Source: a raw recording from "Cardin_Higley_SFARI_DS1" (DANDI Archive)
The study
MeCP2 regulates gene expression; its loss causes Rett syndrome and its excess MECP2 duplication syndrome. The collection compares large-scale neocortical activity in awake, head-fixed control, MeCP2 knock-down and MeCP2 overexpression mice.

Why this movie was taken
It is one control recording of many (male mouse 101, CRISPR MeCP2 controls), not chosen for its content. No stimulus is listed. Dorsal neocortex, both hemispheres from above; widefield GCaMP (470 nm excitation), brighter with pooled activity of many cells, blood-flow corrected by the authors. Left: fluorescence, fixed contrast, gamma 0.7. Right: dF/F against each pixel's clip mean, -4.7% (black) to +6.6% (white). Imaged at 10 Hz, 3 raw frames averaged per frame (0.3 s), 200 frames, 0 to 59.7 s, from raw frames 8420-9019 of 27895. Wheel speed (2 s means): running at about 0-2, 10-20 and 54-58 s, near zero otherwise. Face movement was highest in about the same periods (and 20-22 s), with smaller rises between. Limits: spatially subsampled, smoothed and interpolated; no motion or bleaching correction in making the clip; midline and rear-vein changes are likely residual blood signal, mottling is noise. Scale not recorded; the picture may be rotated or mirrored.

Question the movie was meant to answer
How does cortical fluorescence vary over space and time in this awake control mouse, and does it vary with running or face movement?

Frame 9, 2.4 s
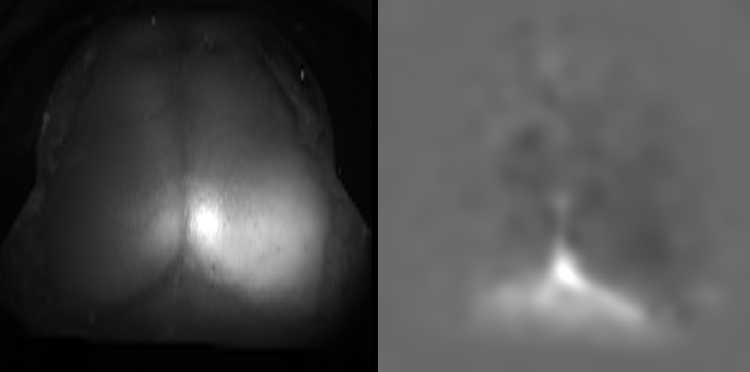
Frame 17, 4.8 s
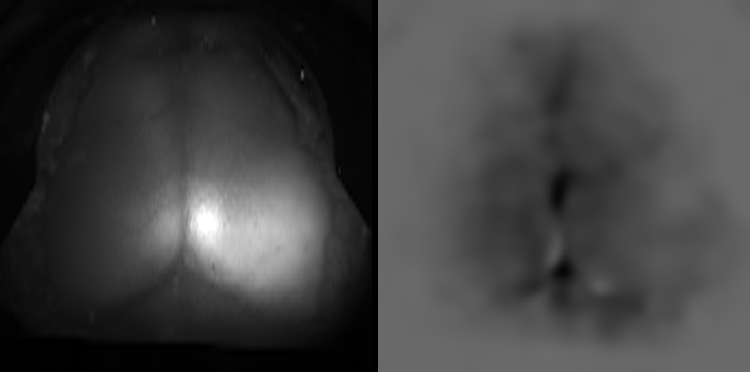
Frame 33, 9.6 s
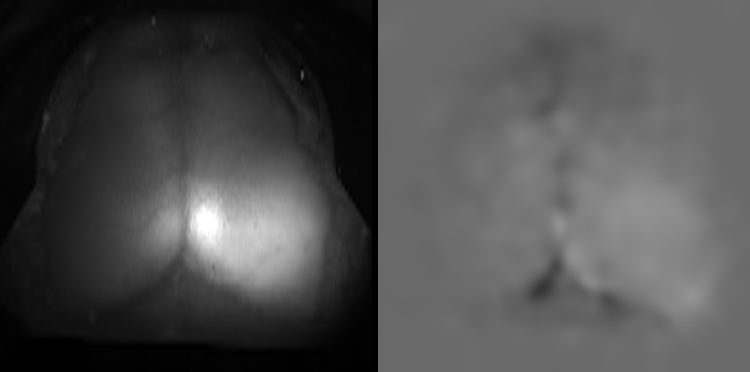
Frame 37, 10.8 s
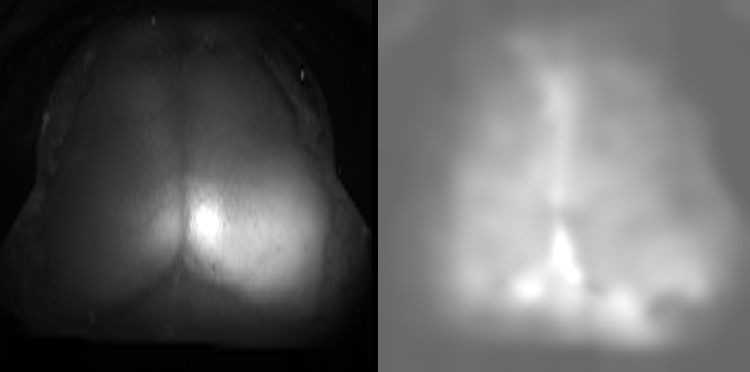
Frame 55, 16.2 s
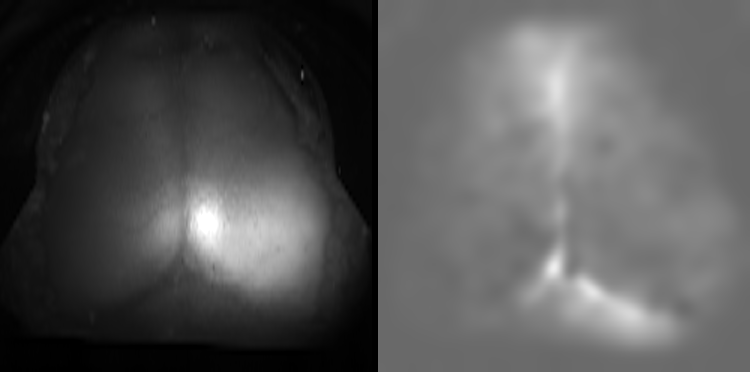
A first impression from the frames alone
A patch that changes in the opposite direction to the venous confluence in both states. Seen: the patch is darker than its surroundings when the confluence is bright (1.5, 11.7, 13.5, 15.3, 16.8, 54.3, 56.1 s). It is brighter than its surroundings when the confluence is dark (25.5, 28.8, 36.9, 39.0, 40.8, 43.5, 43.8 s). The notes mention a bright patch once (43.8 s) but not this repeated sign reversal. Inference: three causes are possible. A vessel there could gain blood as the sinuses lose it, the haemodynamic correction could overshoot locally, or the brain could tilt or shift slightly with running and move a steep brightness edge across the pixels. The third would weaken the notes' argument that the veins change purely in place.

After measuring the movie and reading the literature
Weakly responding spot beside vein, not opposite signal
In one mouse, a small spot beside a large rear vein looks dark when the vein brightens and bright when it darkens, but it mostly rises and falls together with the vein, only less than its neighbours, so the apparent reversal is mainly a contrast effect.

The decisive test, the uncorrected and reference channels over the full recording, could not be run here. What follows rests on two one-minute clips of one mouse.

Over the rear cortex of this running mouse, the large dural veins brighten in the corrected signal while the animal runs and darken at rest. The first reader noticed a small spot, just beyond the end of the transverse vein, that seemed to do the reverse.

The visual impression is real. Relative to three neighbouring areas the spot is darker in 87% of 63 frames when the venous confluence is bright and brighter in 89% of 99 frames when it is dark. It survives shifting the measured area.

The stated meaning is not supported. The spot's own signal correlates with the confluence at +0.76, and with its hemisphere at +0.90. It is below zero in only 9 of 63 bright frames and above zero in 6 of 99 dark frames. The confluence is clipped by the display in a third of frames; in the unclipped frames the correlation is still +0.63. The fluorescence panel, which was neither smoothed nor damped like the change panel, shows the same: the spot rises by 1.6% where its neighbours rise by 3.2 to 5.5%. It responds less than its surroundings, so it looks inverted in both directions. Clip-making did not create the notch, though subtracting the clip mean does set what looks bright or dark.

Could brain movement explain it? Apparent displacement accounts for 38% of the spot's contrast over time, which speaks for movement, but both follow running. The estimates disagree in sign between brain regions, and each, multiplied by the local brightness gradient, predicts far too little: +0.08 to -0.13% against -0.84%. Movement is at most a small contributor.

The notch returns in 1 of 5 other movies, the same mouse's second clip, more weakly (50 of 77 dark frames) and again with a positive absolute correlation. Other mice have gain dips elsewhere; none was recognised at this place, but this was partly by eye.

Why the gain is low is untested. A weak opposite vessel hidden under scattered light is not excluded: the regression that removes hemisphere activity cannot separate the spot from the area above, and gives a small negative venous weight in another part of cortex.

The record mentions only residual blood signal in the rear veins; no source paper was found. Loss of haemoglobin from large veins during running, with gain in other vessels, is published (PMC11931294), as are running-related blood artefacts in fluorescence (PMC12119086). Nothing of biological interest is left beyond one animal's local feature.

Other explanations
1. A vessel gaining blood as the sinuses lose it (about 8%). For: fixed, compact, near-zero lag; opposite changes of pial and draining vessels are in print. One region of cortex elsewhere does have a small negative confluence weight (-0.028, interval -0.042 to -0.016; not significant in the other clip), so opposite components are not excluded in general. Against: the spot itself has no negative weight (+0.033, +0.062).
2. Local over-correction of blood signal (about 8%). Overshoot predicts a negative weight, not seen; stronger correction without overshoot is part of the best explanation. Needs the reference channel.
3. Brain shift moving the brightness edge (about 4%). For: in the main clip apparent whole-brain displacement explains 38% of the spot contrast (12% in the other clip), and off-brain texture is nearly still. Against: displacement and confluence both follow running, so that correlation cannot separate them; estimates differ in sign between parts of the brain (dx +0.033 px in the rear right, -0.060 on the left, -0.108 overall), which suggests brightness change leaking into them. Every estimate predicts too little contrast: +0.08 to -0.13% against -0.84% seen, and +0.04 to -0.21% against -0.62% in the other clip.
4. Clip smoothing or damping: excluded as the maker of the notch, since it is present in the left panel.
5. Noise: local contrast is in the lowest 2-3% of brain pixels in both clips, though negative contrast correlation itself is common in cortex (15th-19th percentile).

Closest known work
Nearest: PMC11931294 (opened by keyword passages): in awake mice, locomotion causes an early fall in total haemoglobin in large draining and meningeal veins, while vessels in the whisker region increase. Same: big veins and other vessels respond differently to running, and less blood would fit a brighter vein here. Different: haemoglobin spectroscopy, barrel region, no notch beside the transverse vein.
PMC12119086 (opened by keyword passages): locomotion changes activity-independent GFP fluorescence by about 1%, attributed to vessel dilation and constriction, with small motion. Different: mainly two-photon, no such spot.
PMC4181491 (not opened; abstract opening): most dural vessels constrict during locomotion.
What is left as new: only the place of one low-gain spot in one mouse.

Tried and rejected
Opposite absolute signal: not found in either clip or panel. Negative pixels in two other mice (0.3% and 4.3% of the area counted, lowest -0.02 and -0.67) were found; the lowest in the second lies near the image edge, and they do not bear on this spot. Motion: synthetic 0.3 and 0.5 px shifts recovered, prediction too small; adding displacement to a regression raised R2 from 0.861 to 0.880, and adding the confluence to 0.894, with a negative weight of -0.128 once the neighbours are in the model. That weight is expected because the neighbours contain vein signal, and does not show an opposite spot. Partial correlation on whole-brain average: -0.23 at the spot, -0.41 and -0.35 in neighbouring cortex, so not specific to it. Lag: strongest near zero in the main clip, flat in the other.

